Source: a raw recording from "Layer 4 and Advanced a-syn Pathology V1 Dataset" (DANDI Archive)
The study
Alpha-synuclein preformed fibrils, which seed Lewy-like aggregates, were injected into mouse primary visual cortex (V1), and neuronal calcium was imaged there in vivo: layer 4 in Scnn1a-Cre:GCaMP8s mice 3-6 months after injection, and Thy1-jRGECO1a mice at an advanced stage.

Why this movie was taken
It is one of many runs, collected to follow V1 activity; nobody chose it for what it shows. It is a visual stimulation run (labelled DG, read as drifting gratings) in a live mouse 4 months after injection. Whether this mouse got fibrils or was a control is not stated; stimulus times are not stored. Two-photon GCaMP8s, mainly in layer 4 excitatory neurons, brightens when they fire; it does not label aggregates. Left: fluorescence, fixed contrast. Right: same field, dF/F above each pixel's 30th percentile, black 0% to white +78%; fine speckle is noise, embossed edges are tissue motion. The clip covers 0-59.6 s of a longer run: 150 frames, each averaging 4 raw frames taken at 10 Hz (0.4 s per frame), so fast events are blurred. Frames were rigidly aligned and smoothed. Scale not recorded; the picture may be rotated or mirrored.

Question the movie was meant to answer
Which cells, if any, change in calcium signal during the run, when, and are any changes shared across the field?

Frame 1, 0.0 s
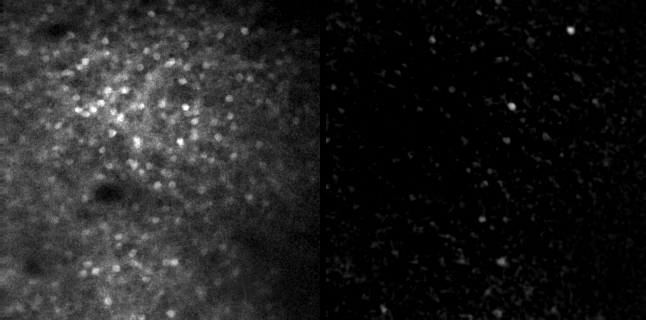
These are layer 4 excitatory neurons of mouse primary visual cortex, packed as small round somata within a haze of labelled dendrites and axons; the dark gaps empty of cells are probably blood vessels. Layer 4 is V1's main thalamic input layer: relay axons from the lateral geniculate nucleus excite these neurons, which amplify the signal through recurrent connections, are held in check by local inhibitory cells, and pass it on to layer 2/3. Spikes open voltage-gated calcium channels, and GCaMP8s brightens as it binds the calcium that enters. A drifting grating normally drives only the neurons whose receptive field and preferred orientation fit it, so a sparse, changing subset should respond. In other work, aggregated alpha-synuclein, a presynaptic protein, disturbs synapses and network activity; whether this mouse carries aggregates is unknown.

At the start the network is mostly quiet. Only a few scattered somata, two most clearly, stand above their own baseline, with a few weaker ones, and the neuropil between them shows no shared rise. These cells have probably fired within the last second or so, spontaneously or to a stimulus. Many somata bright in raw fluorescence are dark in dF/F, so their brightness reflects indicator level or resting calcium rather than a current response.

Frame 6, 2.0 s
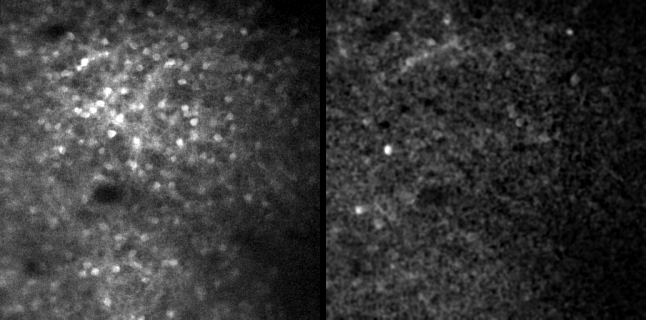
The layer 4 network moves from sparse firing to a weak, shared rise in calcium. From about 0.8 s the neuropil climbs unevenly across most of the field and is highest at 2.0 s, by about 20% around the dense cells and 16% on the other side of the vessel-like gap. Light inside the gap rises almost as much, probably from labelled tissue above and below it, so the gap's dark look in dF/F, where dim areas are damped, says nothing about the source. Neuropil pools many dendrites and axons, so this probably reflects broad synaptic drive, from a grating or a change in arousal. The thin streak near the upper cells may be a dendrite or a slight tissue shift.

The active somata turn over within this rise. One of the two initial cells fades almost to background and the other weakens, as expected when firing slows and calcium is cleared. A different soma peaks near 1.2 s and is nearly gone by 2.0 s, when two others, on the side opposite the initial pair, stand out most. Most somata rise no more than the surrounding neuropil, so the shared input seems to bring few to strong firing.

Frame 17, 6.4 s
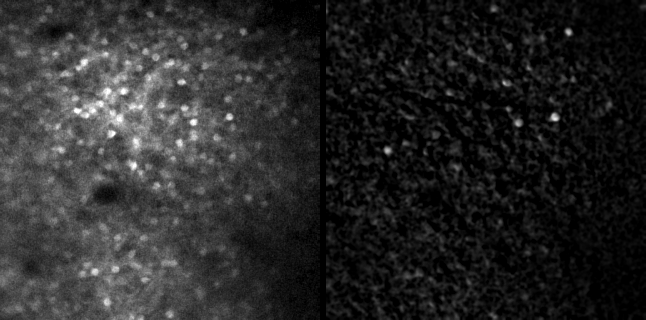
One layer 4 neuron goes through a long bout of firing while shared drive around it comes and goes. The stronger of the two cells standing out at 2.0 s, on the edge of the dense group, stays bright through 6.0 s and is dimmer but still distinct at 6.4 s. GCaMP8s signal from a brief burst usually fades within about a second, so this cell probably kept spiking, either to a grating that suits it or in spontaneous bursts. A close neighbour, the cell that peaked near 1.2 s, fires again from 2.4-2.8 s, peaks near 3.6-4.0 s and is weak by 4.8 s, while the other early cell fades after 2.4 s. The two neighbours overlap without matching, so they may share some input but not one firing pattern. One of the opening pair, near a corner of the field, brightens again at 3.2 and 6.0 s.

The neuropil falls by 2.8 s, is high again at 3.2-4.0 s, sinks by 4.8 s and lifts once more at 6.0 s. The long-firing cell stays bright through these dips, so its response is its own. By 6.4 s activity appears in cells on the far side, including one newly bright soma; slight tissue movement makes weaker changes there unreliable.

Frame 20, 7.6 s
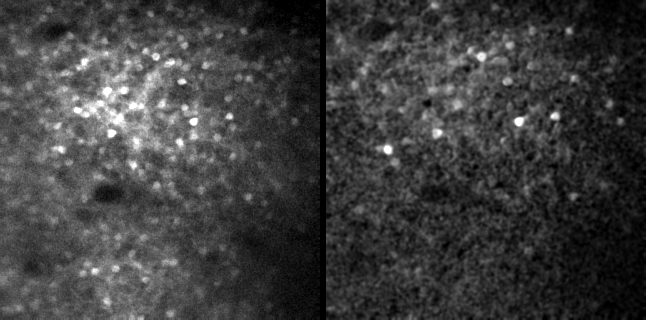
The layer 4 network swings from a lull into a fast shared rise that brings several neurons to strong firing. The neuropil is near baseline at 6.8 s, lifts slightly by 7.2 s and climbs steeply by 7.6 s, by about 20% around the densely packed somata but only 11% beyond the vessel-like gap. Silent somata keep their contrast as the haze around them rises, and the gain is regional, so focus or movement is an unlikely main cause. A grating onset, amplified by recurrent excitation, or a jump in arousal could produce it.

The long-firing neuron on the edge of the dense group, dimmed at 6.4 s, recovers fully by 7.2 s, and a distant one climbs from 6.8 s, so both were active before the steep rise. The latter's neighbour fades until 7.2 s, then rebounds. At 7.6 s at least two more somata stand out abruptly, with weaker ones around them. Many others stay near neuropil level, so the shared drive probably adds to selective inputs and pushes only some cells to strong firing.

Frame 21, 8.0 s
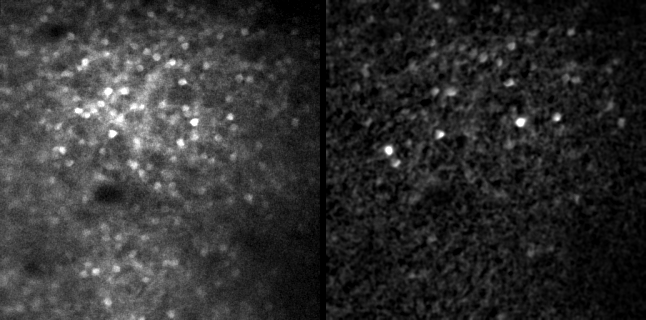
The shared rise loses more than half of its gain within one 0.4 s frame, while a small set of layer 4 neurons keeps its calcium high. The neuropil drops most around the dense group but is still slightly raised, so the broad drive was probably a brief volley, ended by falling input or recruited inhibition. The long-firing soma at the edge of the dense group, one within it and the brightest distant cell stay bright, so they probably kept spiking or began from higher calcium. The brightest distant cell's neighbour weakens.

One soma that appeared abruptly with the rise falls almost as fast, fitting a short burst at most. A cell touching the edge neuron brightens modestly, as do two somata within the dense group.

The cells shift together slightly and some take on lopsided outlines, so those small gains are uncertain. Silent somata lose little of their contrast, so a focus change alone would not explain the fall of the haze.

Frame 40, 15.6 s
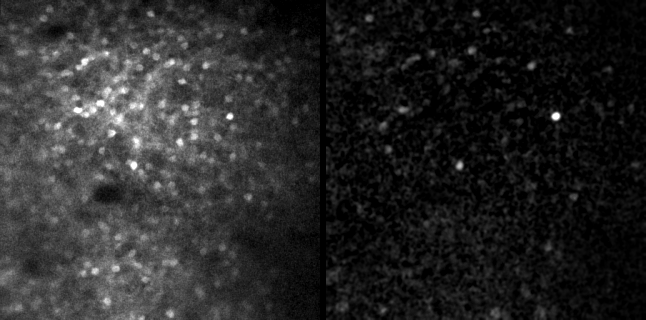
The layer 4 network drops one active set of neurons and recruits a largely different one. The edge neuron, the brightest distant cell and that cell's neighbour stay high through 10.4 s, outlasting a second neuropil rise at 9.2-9.6 s that is nearly as strong as the first. This supports sustained firing rather than a leftover of the earlier volley. By 12.0 s the set is nearly silent, and the edge neuron, active for most of the ten seconds since 2.0 s, keeps only a reduced signal.

The new set starts abruptly at 12.4 s. The cell beside the large vessel-like gap goes off-scale with a thin process lit, probably a dendrite invaded by back-propagating spikes, while neuropil rises around the upper dense group and little beyond the gap. By 12.8-13.2 s roughly ten somata are bright, including a pair at the upper margin. Drive shared within this region, rather than across the whole field, seems to have recruited them. A new grating direction could select this set, but so could spontaneous ensemble activity.

Most of the set fades by 14.4 s, while the vessel-side cell stays off-scale until about 14.8 s. The distant cell's neighbour fires again and remains strongest at 15.6 s, so membership of the two sets overlaps.

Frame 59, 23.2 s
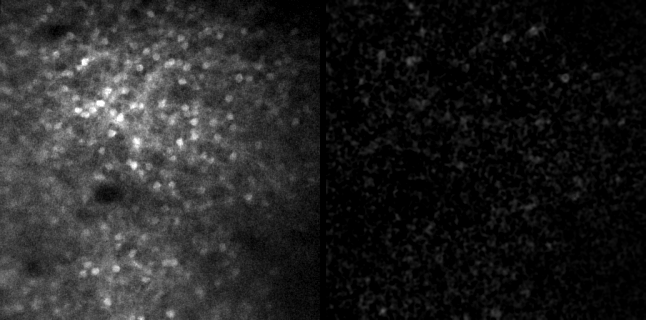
The layer 4 network falls into a lull, broken only by brief firing in a few neurons. The distant cell's neighbour, strongest at 15.6 s, weakens by 16.8 s and is barely detectable at 18.0 s, so its bout has probably ended and its calcium is being cleared. The vessel-side cell also declines, while a few cells near it show weak gains at 16.8 s within slightly raised neuropil.

At 17.2-18.0 s nearly the whole field drops below its usual low level, deepest at 17.6 s, then recovers by 18.8 s, starting on the far flank. The haze falls by about 14% while silent somata keep almost all of their contrast against it. That fits withdrawn synaptic drive, as in a cortical down state, better than a focus change.

The vessel-side cell fires again at 20.8-21.2 s, with a few of its 13.2 s partners only faintly raised, and is faint by 22.0 s, when two other somata rise weakly. It can therefore fire without strong activity in the whole set. By 23.2 s no cell stands out strongly; if a grating is on screen, it drives few of these neurons.

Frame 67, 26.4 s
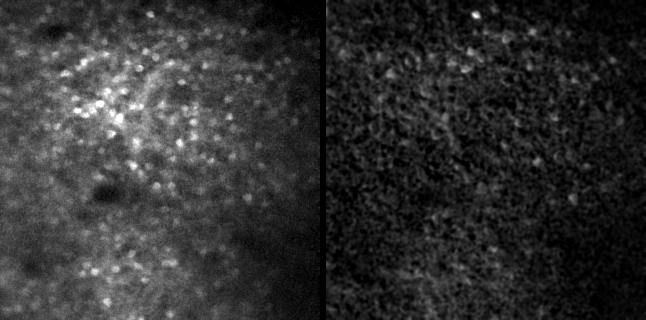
The layer 4 network leaves its lull as a field-wide rise in calcium gives way to selective firing in a set of neurons that largely repeats the 13.2 s one. At 23.6 s the neuropil lifts by about a tenth on both sides of the vessel-like gap, while only one soma stands out clearly. By 24.4 s the rise has shrunk toward the upper cells and several scattered somata are bright, one with a short attached process, probably a dendrite. Ten of the fifteen cells most active at 24.4-25.2 s also fired at 12.4-13.6 s, where about three would be expected by chance, among them the cell with the process, a neuron at the upper margin and, more weakly, the vessel-side cell. Recurrence after about 12 s fits a repeated grating feature or a recurring spontaneous ensemble.

The set then thins unevenly. Another returning soma in the upper group brightens by 24.8 s and lasts through 26.0 s, while the cell with the process is faint by then. The upper-margin neuron stays bright from 24.4 to 26.4 s, so it probably keeps spiking. Two distant somata rise weakly at 26.0 s.

Neuropil rises again at 26.4 s, but tissue movement at 25.2 and 26.4 s makes that rise and the weak upper cells uncertain.

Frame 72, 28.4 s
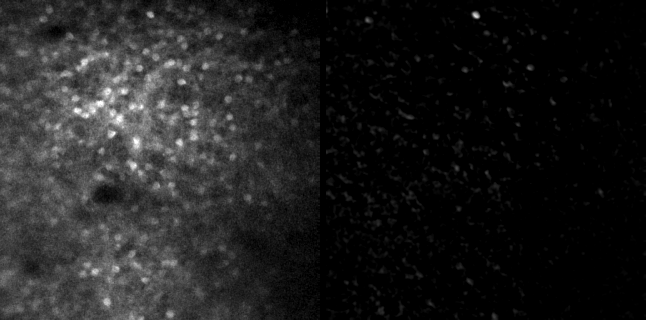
The layer 4 network loses its shared drive, and one neuron at the upper margin keeps firing largely on its own. That cell stays bright through 26.8 s, dims at 27.2-27.6 s and recovers by 28.0 s, so it probably fired in two bouts rather than steadily. Several upper-group somata are still distinct at 26.8 s, as the neuropil falls, which makes their doubtful gains at 26.4 s more credible. They have mostly faded by 27.2 s, and a soma toward the far side appears only briefly at 26.8 s.

The neuropil lifts again at 28.0 s, though streaked outlines suggest movement contributes. By 28.4 s nearly the whole field sinks well below its usual level, much as at 17.6-18.0 s, while the upper-margin cell stays bright. Withdrawn synaptic drive or recruited inhibition could silence the rest. The haze falls by about 12% in one frame while silent somata keep nearly all of their contrast, so a focus change is at most a small part of it.

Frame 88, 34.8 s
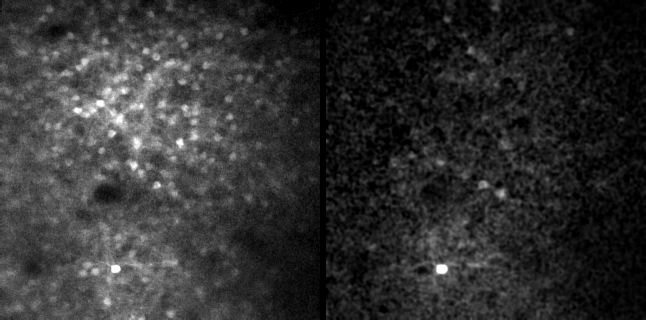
One layer 4 neuron fires far harder than its neighbours after a lull in which most of the network contributes little. Almost the whole field lies below its usual level at 28.8-29.6 s, when the upper-margin cell is fading but still just visible. The neuropil then recovers at 30.0, 31.2-31.6 and 33.2-33.6 s and sinks between, with deep lows at 30.8 and 32.0-32.4 s. Silent somata keep nearly all of their contrast through these lows, so synaptic drive is probably waxing and waning; only the rise at 30.0 s comes with softened somata that suggest a focus or movement change. Single upper somata flare at 31.6 and 33.2-33.6 s and then fade within about a second.

From 34.4 s a soma beyond the gap, unremarkable at 33.6 s, brightens, and at 34.8 s it exceeds the display range, probably from a dense spike burst. Thin processes light up on either side of it, fitting dendrites invaded by back-propagating spikes, or axon. The neuropil rise is about three times larger on its side of the gap than around the dense group, so the haze there is probably its out-of-focus arbor plus local input. Adjacent somata stay dark, so proximity does not predict firing. Two somata nearer the gap rise modestly.

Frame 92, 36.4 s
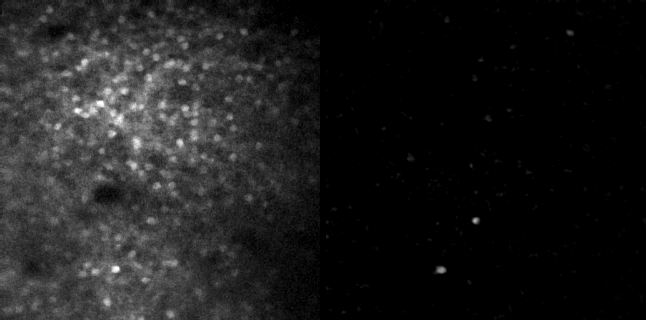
The layer 4 network loses its broad drive again, and the hard-firing neuron winds down while a neighbour takes a brief turn. The neuropil stays raised at 35.2 s, most strongly on the hard-firing cell's side of the vessel-like gap, then falls until nearly the whole field is below its usual level at 36.4 s. The hard-firing cell stays off-scale through 35.6 s and declines through 36.4 s, probably as calcium is cleared from a large load, perhaps with a few late spikes. Its processes vanish by 35.2 s; thin dendrites clear calcium faster than a soma, but a slight shift in focus could also hide them.

The two somata nearer the gap fade by 36.0 s. Another, between them and the hard-firing cell, appears at 35.6 s, peaks at 36.0 s and weakens at 36.4 s, so it fired as shared drive was falling, probably on its own input.

Upper somata look clearer as the haze falls, but silent ones gain no contrast of their own. The drop is therefore mainly a real loss of neuropil signal, probably withdrawn synaptic drive.

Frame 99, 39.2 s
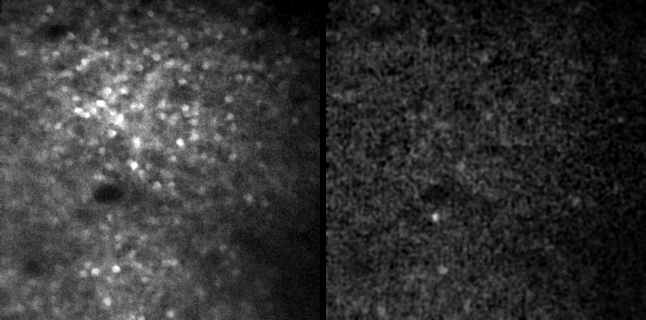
The layer 4 network regains a weak shared rise while the hard-firing neuron holds a low plateau and one cell beside the vessel-like gap starts to fire. The field is still below its usual level at 36.8 s, lifts slightly at 37.2 s, sinks again by 37.6 s, then climbs from 38.4 to 39.2 s. Silent somata keep their contrast through the climb, so returning synaptic drive is more likely than a focus change.

The neighbour that peaked at 36.0 s is gone by 37.6 s. The hard-firing cell instead stays nearly level, at around half of the display range, from 36.8 s to the end of the interval, though against rising haze it stands out less at 38.8-39.2 s. Calcium clearing from one burst should keep falling, so occasional spikes probably prolonged the signal for about four seconds after its peak.

The gap-side soma is faint at 38.4 s and strengthens through 39.2 s, outpacing the tissue around it, which suggests its own firing on top of any shared drive. An upper soma flares at 37.2 s but soon fades.

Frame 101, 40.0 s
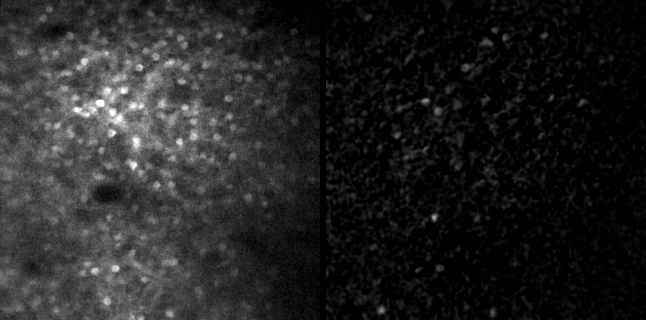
The layer 4 network loses its weak shared rise within 0.8 s, while the gap-side neuron holds most of its calcium. The neuropil falls at 39.6 s and again by 40.0 s, to below its usual level across most of the field. Upper somata look crisper as the haze falls, but silent ones gain no contrast of their own, so withdrawn synaptic drive explains this better than refocusing. Lopsided outlines still make the scattered weak gains among upper somata at 40.0 s insecure as evidence of firing.

The gap-side cell stays distinct throughout and dims only modestly, which favours continued spiking on its own input over a passenger role in the shared rise. The formerly hard-firing cell drops to about half of its plateau, now about five seconds past its peak, so its late spiking has probably ended. Two somata at the far margin stand out by 39.6 s as the neuropil drops; one persists while the other weakens, consistent with separate brief bouts.

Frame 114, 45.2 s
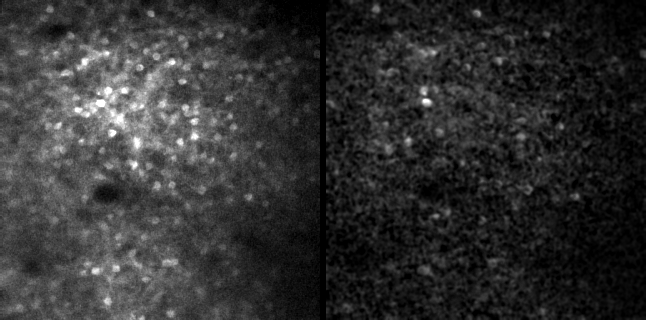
The layer 4 network sinks into another low, then passes through a series of shared rises, the last bringing a neighbouring pair of neurons to firing. Nearly the whole field lies below its usual level at 40.4-41.2 s. At 42.0-42.8 s the neuropil is raised on both sides of the vessel-like gap. Few dense-group somata stand out then, but two at the upper margin do, and the gap-side cell, faint at 40.4 s, fires again. The haze withdraws at 43.2 s, returns mainly around the upper cells at 44.0 s, thins at 44.4 s and peaks again at 45.2 s, leaving the far side weaker each time. The drive is thus partly regional by now. Streaked outlines at 41.6-42.4 s make movement a contributor there. The low follows those near 29, 32.4 and 36.4-37.6 s at roughly 4 s spacing, as a regularly timed input such as a stimulus cycle could produce.

At 45.2 s one dense-group soma is clearly brightest. It was already distinct at 40.0 and 41.6 s and weak at 43.6-44.4 s, so it probably fires intermittently, now harder. The soma touching it brightens less and only at 45.2 s. One upper-margin cell bright at 42.4 s returns, matching the first and last rises.

The gap-side cell fades by 44.4 s, ending its second bout.

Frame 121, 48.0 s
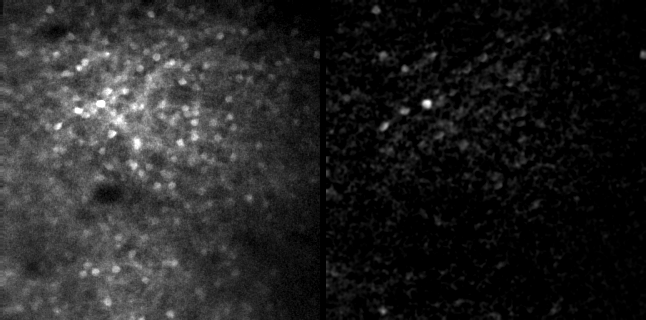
The brightest dense-group neuron fires again while shared drive builds and collapses around it, strengthening the case that it spikes intermittently on its own input. It dims through 46.0-46.8 s, although the neuropil is high at first, then brightens by 47.2 s and stays bright to 48.0 s as the field sinks below its usual level. Being out of step with the haze argues against a passive share of it or a focus change alone. The soma touching it fades by 46.0 s and does not rejoin, so their pairing at 45.2 s was brief.

During the shared rise, two upper somata take turns: one flares at 46.0 s, another at 46.4 s, when several weaker cells also stand out. Two of these are the edge neuron that fired so long in the opening seconds and its close neighbour, again active together at 45.2-46.4 s though more weakly. Most are gone by 47.2 s, fitting short bursts under broad, briefly effective drive.

Two somata beside the persistent cell brighten weakly at 47.6-48.0 s. Streaked outlines show movement then, so these gains are uncertain.

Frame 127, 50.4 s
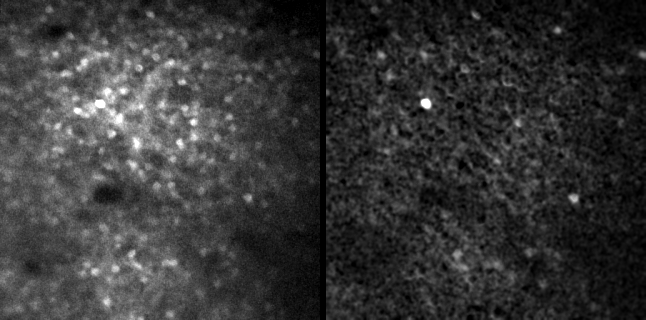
The layer 4 network drops into a deep low and then regains shared drive, while the persistent dense-group neuron starts a stronger bout. At 48.4-48.8 s nearly the whole field falls far below its usual level, and that cell dims with it but stays visible. It brightens by 49.2 s and is near or above the display limit at 49.6-50.4 s. Because it passes its 48.0 s level while the neuropil is still low at 49.6 s, it probably resumed dense spiking rather than only regaining what the field had lost.

Its two weakly bright companions linger through the low but vanish as the field recovers, so they did not join the new bout.

A soma well outside the dense group stands out by 49.6 s and holds through 50.4 s, fitting repeated spikes. The neuropil rises unevenly, then broadly at 50.4 s, with the vessel-like gap darker. Softer upper somata at 50.4 s suggest focus change adds to that last rise, and a few weak gains beyond the gap are uncertain.

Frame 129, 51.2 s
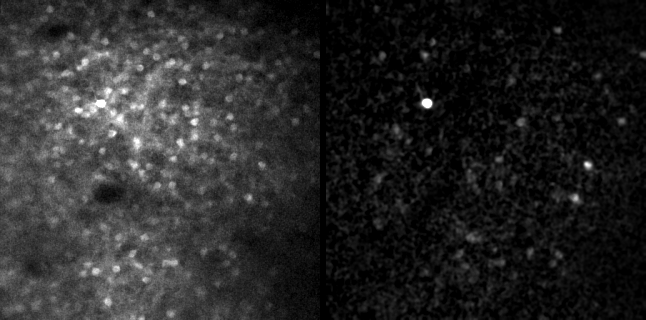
The layer 4 network loses its shared drive again within 0.8 s, while the persistent dense-group neuron keeps up its bout. The neuropil thins at 50.8 s and drops to near or below baseline over much of the field by 51.2 s, more completely around the upper cells than beyond the vessel-like gap. The persistent cell stays off-scale throughout, which favours continued dense spiking, although clipping hides any change at its peak. A faint thin streak beside it at 51.2 s may be a dendrite carrying back-propagating spikes, but it is barely above noise.

The soma outside the dense group weakens by 51.2 s, just as a nearby one, not distinct at 50.8 s, becomes bright. Its abrupt onset against falling neuropil suggests a fresh burst on its own input. Another dense-group soma flares at 50.8 s and is faint 0.4 s later, fitting a brief burst at most. Many somata look crisper at 51.2 s, but silent ones have no more contrast than before. The clearer view comes mainly from the loss of haze, probably withdrawn synaptic drive, and only the scattered weak gains remain doubtful.

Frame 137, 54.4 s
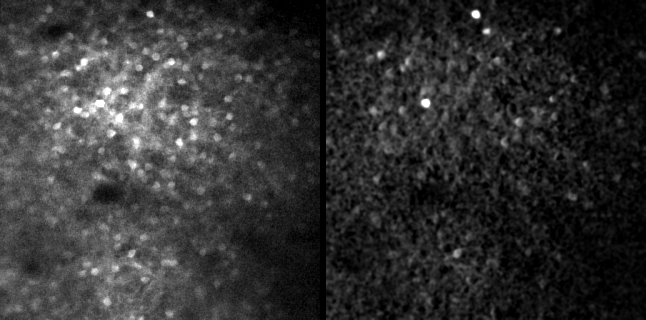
The layer 4 network recruits a partly familiar set of neurons on one side of the field while the persistent neuron sustains its bout. The two active somata outside the dense group fade by 51.6-52.4 s, and most of the field sits low. By 52.8 s two neighbouring upper-margin neurons jump off-scale together after a faint rise at 52.4 s, clearest in the outer one. This is the pair that fired together at 12.8-13.6 s, and the soma nearer the vessel-like gap that joins them is the vessel-side cell of that set. A soma touching the persistent cell also joins, as it did at 45.2 s. A haze limited to the upper dense group accompanies them, while the tissue beyond the gap gains little. Local shared input, perhaps a grating feature returning, could re-engage these cells; other members of the earlier set stay quiet, so the match is partial.

The set then diverges. The outer margin cell stays off-scale through 54.4 s, while its neighbour weakens, as do the touching and gap-side somata. The persistent cell has been near or above the display limit for about five seconds, so it probably kept spiking.

Neuropil nearly vanishes at 54.0 s, then rises broadly at 54.4 s. Silent somata keep their contrast through this swing, which fits returning drive better than a focus change.

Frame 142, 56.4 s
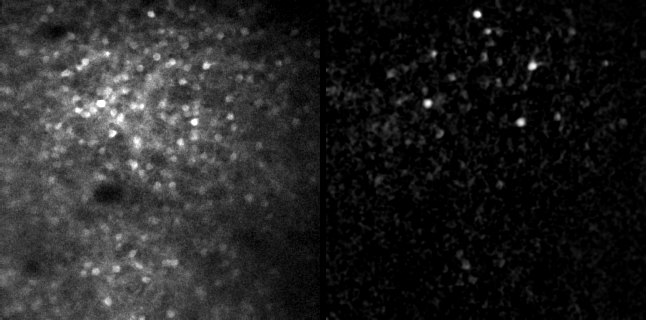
Two more layer 4 neurons fire in turn, while the persistent neuron and the outer margin cell begin to wind down. A soma on the opposite flank of the dense group from the persistent cell, weakly raised at 54.4 s, goes off-scale by 54.8 s, fitting a dense spike burst. It is the distant cell that fired hard at 7.6-10.4 s, and the neighbour active with it then brightens again, more modestly, peaks near 55.2 s and fades by 56.4 s. Their shared return suggests common input. A thin process leaves the off-scale cell on its neighbour's side, probably a dendrite invaded by spikes. It is gone by 55.6 s while the soma stays bright, as expected if thin dendrites clear calcium faster.

As that cell declines, a neuron nearer the upper margin appears at 56.0 s and strengthens by 56.4 s, just as the neuropil collapses. Rising against the loss suggests its own firing. It was also among the strongest at 13.2 and 24.4 s, when it showed a similar short process. The persistent cell dims slightly after about seven seconds, so its spiking may be slowing.

The neuropil also dips at 55.2 s and partly returns, so broad drive does not set the order of these bouts.

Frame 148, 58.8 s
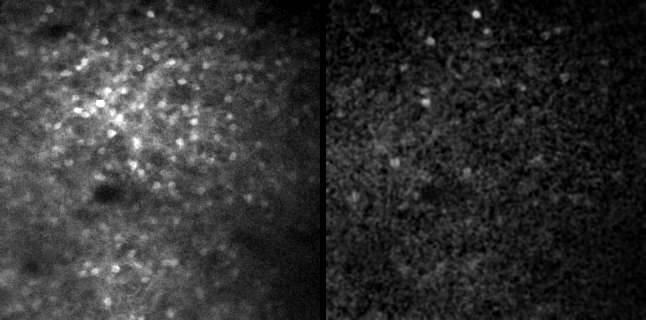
The layer 4 network passes through another deep low, then regains shared drive with a partly new set of active neurons. By 57.6 s nearly the whole field lies about 15% below its usual level and only a few somata stay visible, while silent somata keep their contrast, so withdrawn synaptic drive fits better than a focus change. The neuron recruited at 56.0 s has almost vanished by then, so its bout was short, while the persistent cell and the flank cell fade more gradually, as expected if spiking has slowed and calcium is being cleared.

At 58.0 s, with neuropil still low, a different soma farther out on that flank becomes bright, then weakens. One in the upper group peaks at 58.4 s. Both onsets fit brief bursts on selective input.

Neuropil then climbs broadly by 58.8 s. The outer margin and persistent cells brighten again, perhaps through renewed firing, and three somata near the vessel-like gap rise weakly, but the flank cell does not recover. Returning synaptic drive is the likeliest cause of this swing.

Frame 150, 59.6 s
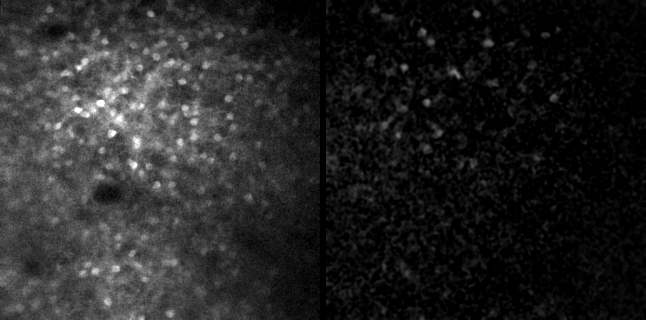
The layer 4 network loses its shared drive once more as the clip ends, leaving weak, scattered activity. The neuropil stays raised at 59.2 s, then drops to near or below its usual level across most of the field by 59.6 s, most completely away from the dense group's flank. The persistent and outer margin cells weaken but remain visible, so their renewed firing was probably slight. The gap-side somata raised at 58.8 s are nearly gone, fitting brief bursts at most.

Several upper somata, one with an elongated outline, stand out at 59.2 s and partly persist as the haze falls. Lopsided outlines at 59.2 s point to movement, so these gains are not secure firing.

Over the minute, individual neurons fired in selective, staggered bouts, and parts of the active sets returned: most of the 24.4 s set had fired at 13.2 s, and the upper-margin pair and the distant pair came back near the end. Shared neuropil swings recurred without bringing most cells to fire. In the second half their lows came about every 4 s, as a repeating stimulus could cause, but without stimulus times no single response can be assigned to a grating, nor can any effect of aggregates be judged.

